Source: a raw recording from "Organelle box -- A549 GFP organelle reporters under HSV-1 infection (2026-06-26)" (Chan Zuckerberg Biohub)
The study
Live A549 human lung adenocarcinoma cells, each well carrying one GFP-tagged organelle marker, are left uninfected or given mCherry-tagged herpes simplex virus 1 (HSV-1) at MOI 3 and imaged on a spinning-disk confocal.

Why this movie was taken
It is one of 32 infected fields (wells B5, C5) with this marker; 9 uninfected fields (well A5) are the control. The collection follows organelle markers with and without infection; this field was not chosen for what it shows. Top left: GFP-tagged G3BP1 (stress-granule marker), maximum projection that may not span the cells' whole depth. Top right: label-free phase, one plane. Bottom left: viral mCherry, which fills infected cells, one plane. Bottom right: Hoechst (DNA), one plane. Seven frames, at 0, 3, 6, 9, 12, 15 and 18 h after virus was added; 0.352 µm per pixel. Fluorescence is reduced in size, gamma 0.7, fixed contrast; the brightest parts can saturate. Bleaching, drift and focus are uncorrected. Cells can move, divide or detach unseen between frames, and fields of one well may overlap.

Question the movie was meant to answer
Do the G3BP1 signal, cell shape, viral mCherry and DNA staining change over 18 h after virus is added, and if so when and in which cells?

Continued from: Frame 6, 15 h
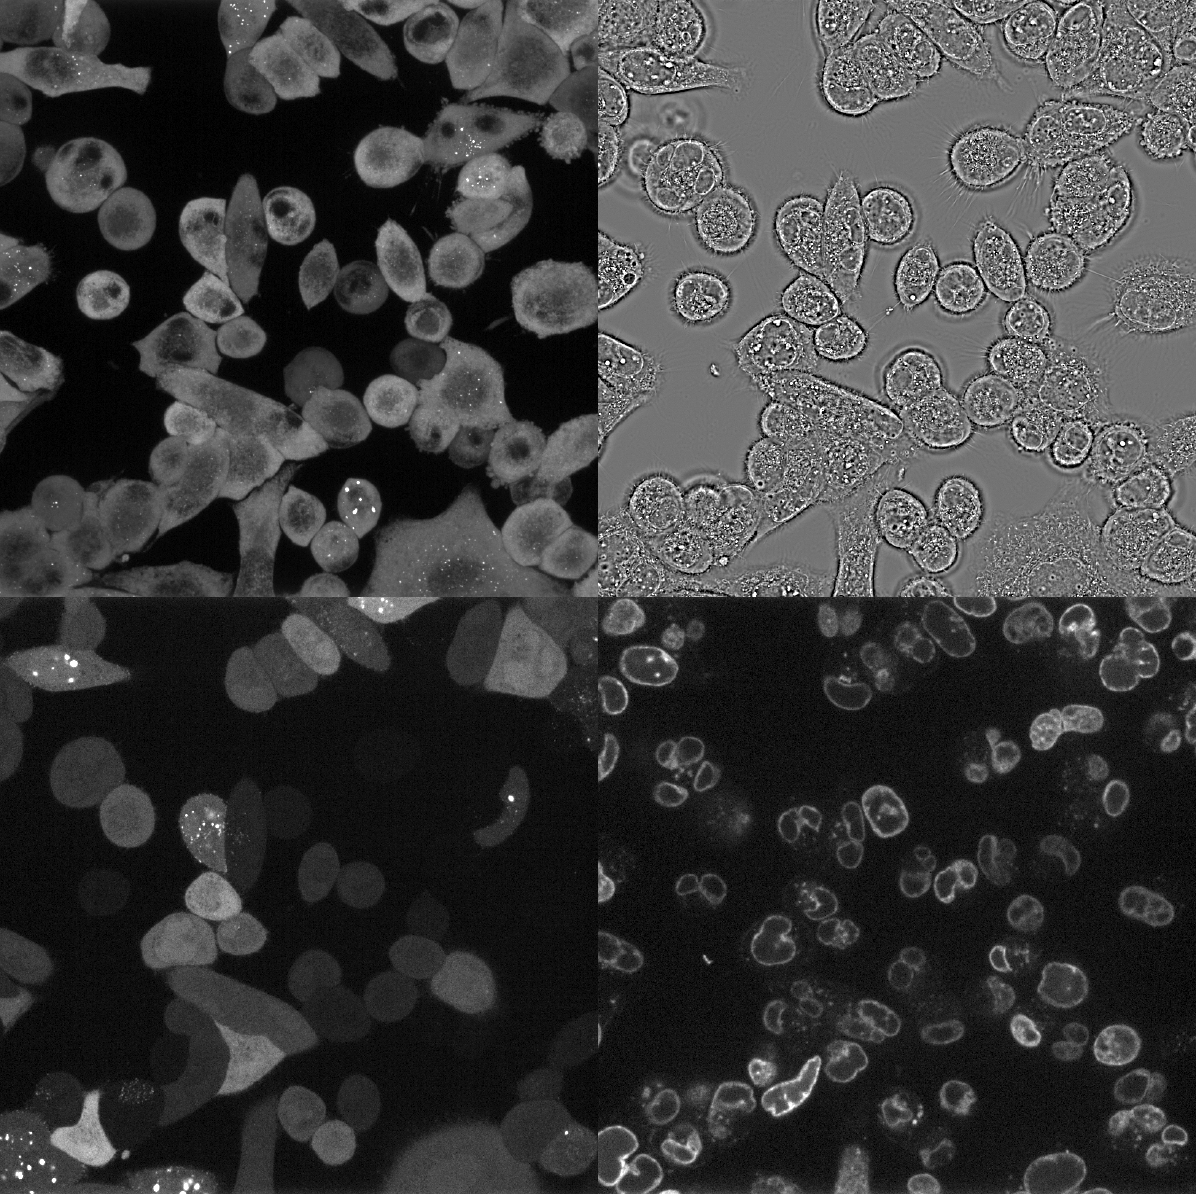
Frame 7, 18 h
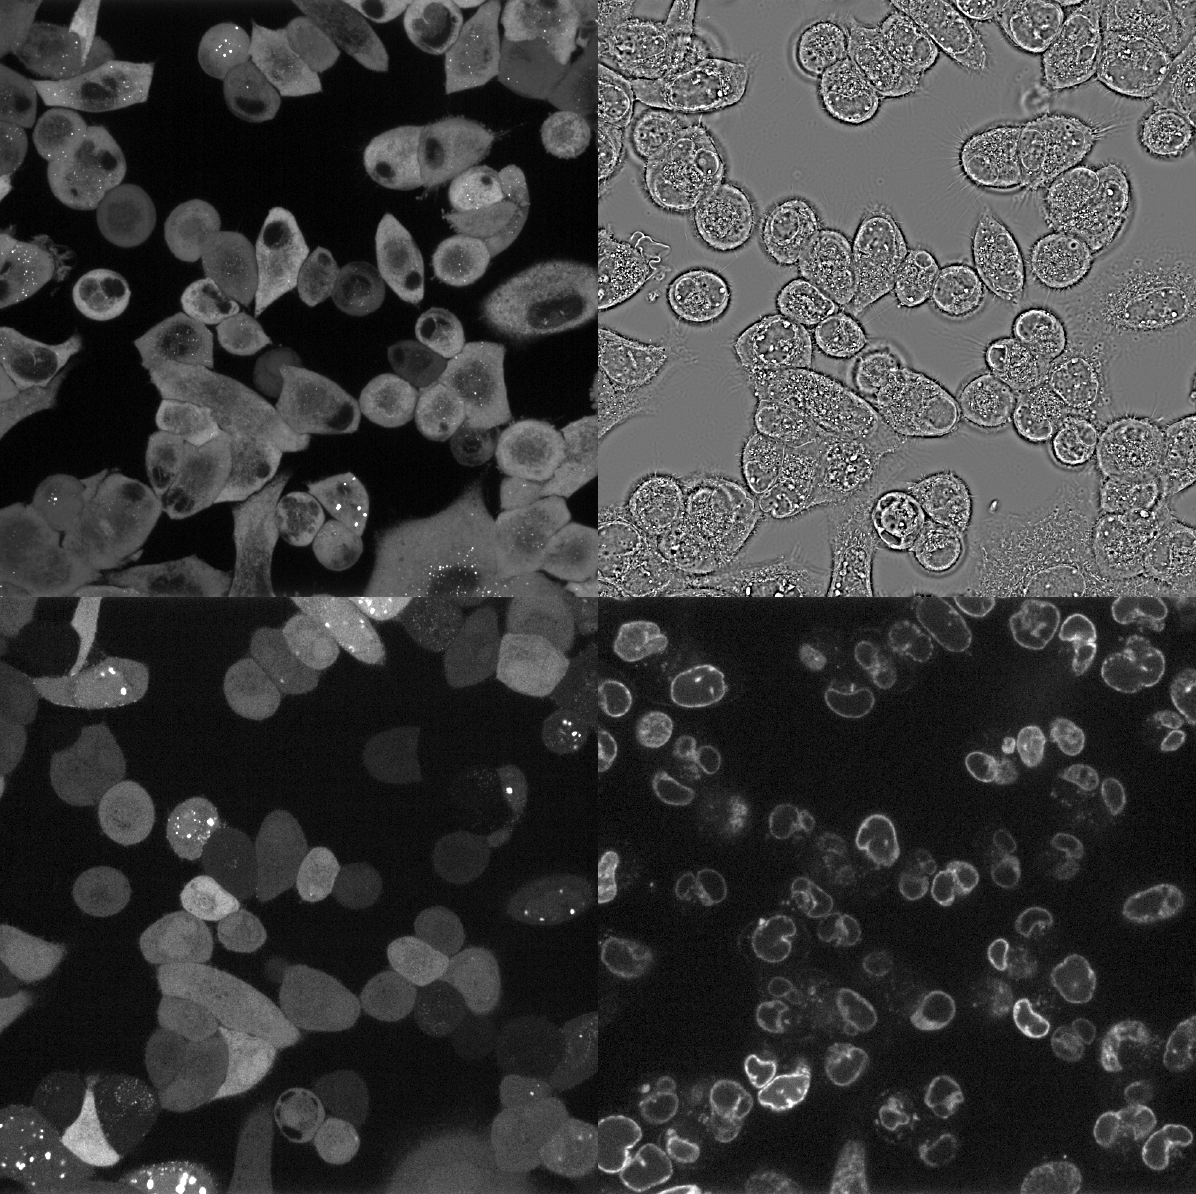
HSV-1 gene expression is still climbing at 18 h: several cells that were faint at 15 h are clearly brighter in mCherry, but a few still lack visible reporter. In several nuclei sharp voids in the G3BP1 signal, like those already present at 12–15 h, line up with DNA-poor interiors bounded by chromatin rims. Replication compartments may have swollen these nuclei until little cytoplasm lies above or below them; in Vero cells nuclear volume grows by 12 h of infection (PMC6832731).

One mCherry-positive cell beside the small cell with large foci has become vacuolated, with mCherry excluded from several pockets around its already clumped nucleus, suggesting late cytopathic damage; death is not established.

Condensation still differs from cell to cell. The small cell keeps its large foci, and the very large flat cell has brighter ones crowded around its nucleus. A contracting cell without clear mCherry, whose DNA still has ordinary texture, has lost most of its foci, so loss need not follow strong viral expression.

Rounding is partly reversible: one round cell has elongated as its mCherry rose, and the flat cell that had contracted by 15 h without reporter has spread again and turned on mCherry, so cell shape is not a one-way infection stage.

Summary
HSV-1 gradually takes over these A549 cells, on a different schedule in each cell. G3BP1 is dispersed while translation runs and condenses when initiation stalls and mRNA leaves polysomes. At 0 and 3 h it is almost uniformly cytosolic. By 6 h a minority of cells carry many foci, and one cell shows clear if faint mCherry. The layer, already reshaping at 3 h, retracts widely by 6–9 h, before most cells have detectable reporter. About twenty cells express mCherry at 9 h, more than half at 12 h and most at 15 h, with brightness still rising at 18 h. From 6–9 h in the first cells, and commonly by 15–18 h, nuclei become hollow with DNA at the rim, probably because replication compartments displace chromatin. Most mCherry-positive cells keep G3BP1 dispersed, consistent with viral restraint of granules, but one retains foci and a very large flat cell regains many at 15–18 h. Some rounded cells spread again. By 18 h one positive cell is vacuolated.

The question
The movie answers most of this once uninfected fields are set beside it. mCherry is clear in one cell at 6 h and spreads from 9 to 18 h; shape changes from 3 h and strongly by 6–9 h; hollow nuclei are conspicuous from 9 h. Three uninfected fields show no mCherry and no hollow nuclei; their cells keep spreading and some divide, and dense groups of G3BP1 foci stay rare. Retraction, foci and chromatin change therefore follow infection, although those fields start sparser. Foci relate to mCherry early: at 9 h dense groups lie mostly in cells with little or no reporter, here and in two other infected fields, but by 15–18 h some bright cells have them too. Flat cells reveal foci more easily, so this is not proof of suppression. Diffuse G3BP1 per cell area falls by about a third, against 5–14% in uninfected fields, so bleaching alone does not explain it; host shutoff or cells rising out of the projected depth could. Still unresolved: dark cells may be infected, early DNA is partly out of focus, and nothing here reports translation directly.

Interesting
1. The small foci-bearing cell has about ten foci at 6 h but fewer, larger ones by 15–18 h, while its mCherry stays dimmer than its neighbours'. Its condensates may fuse, and stalled translation may slow viral expression. In other work HSV-1 strains F and KOS do not accumulate stress granules, whereas vhs-defective strains do so late (PMC4810271), so such cells may be ones where restraint fails. Confidence is low, from one cell. Faster imaging, eIF2α phosphorylation, puromycin labelling and PKR- or G3BP1-knockout cells would test this.

2. Some nuclei lose their even DNA filling while mCherry is faint or absent, as in the cell that rounded by 15 h and a flat cell whose reporter appeared only at 18 h. Viral replication may run ahead of visible reporter. Confidence is moderate, limited by focus. ICP8 staining, confocal stacks and a viral polymerase inhibitor would test it.

3. mCherry puncta accumulate in some cells from 9 h, and almost none coincide with G3BP1 foci. They may be aggregates or lysosomes, where mCherry resists degradation. Uninfected fields show no such increase, so ordinary autofluorescence is unlikely, but the puncta's identity is uncertain; LAMP1 staining, autophagy inhibition and an untagged virus would help.

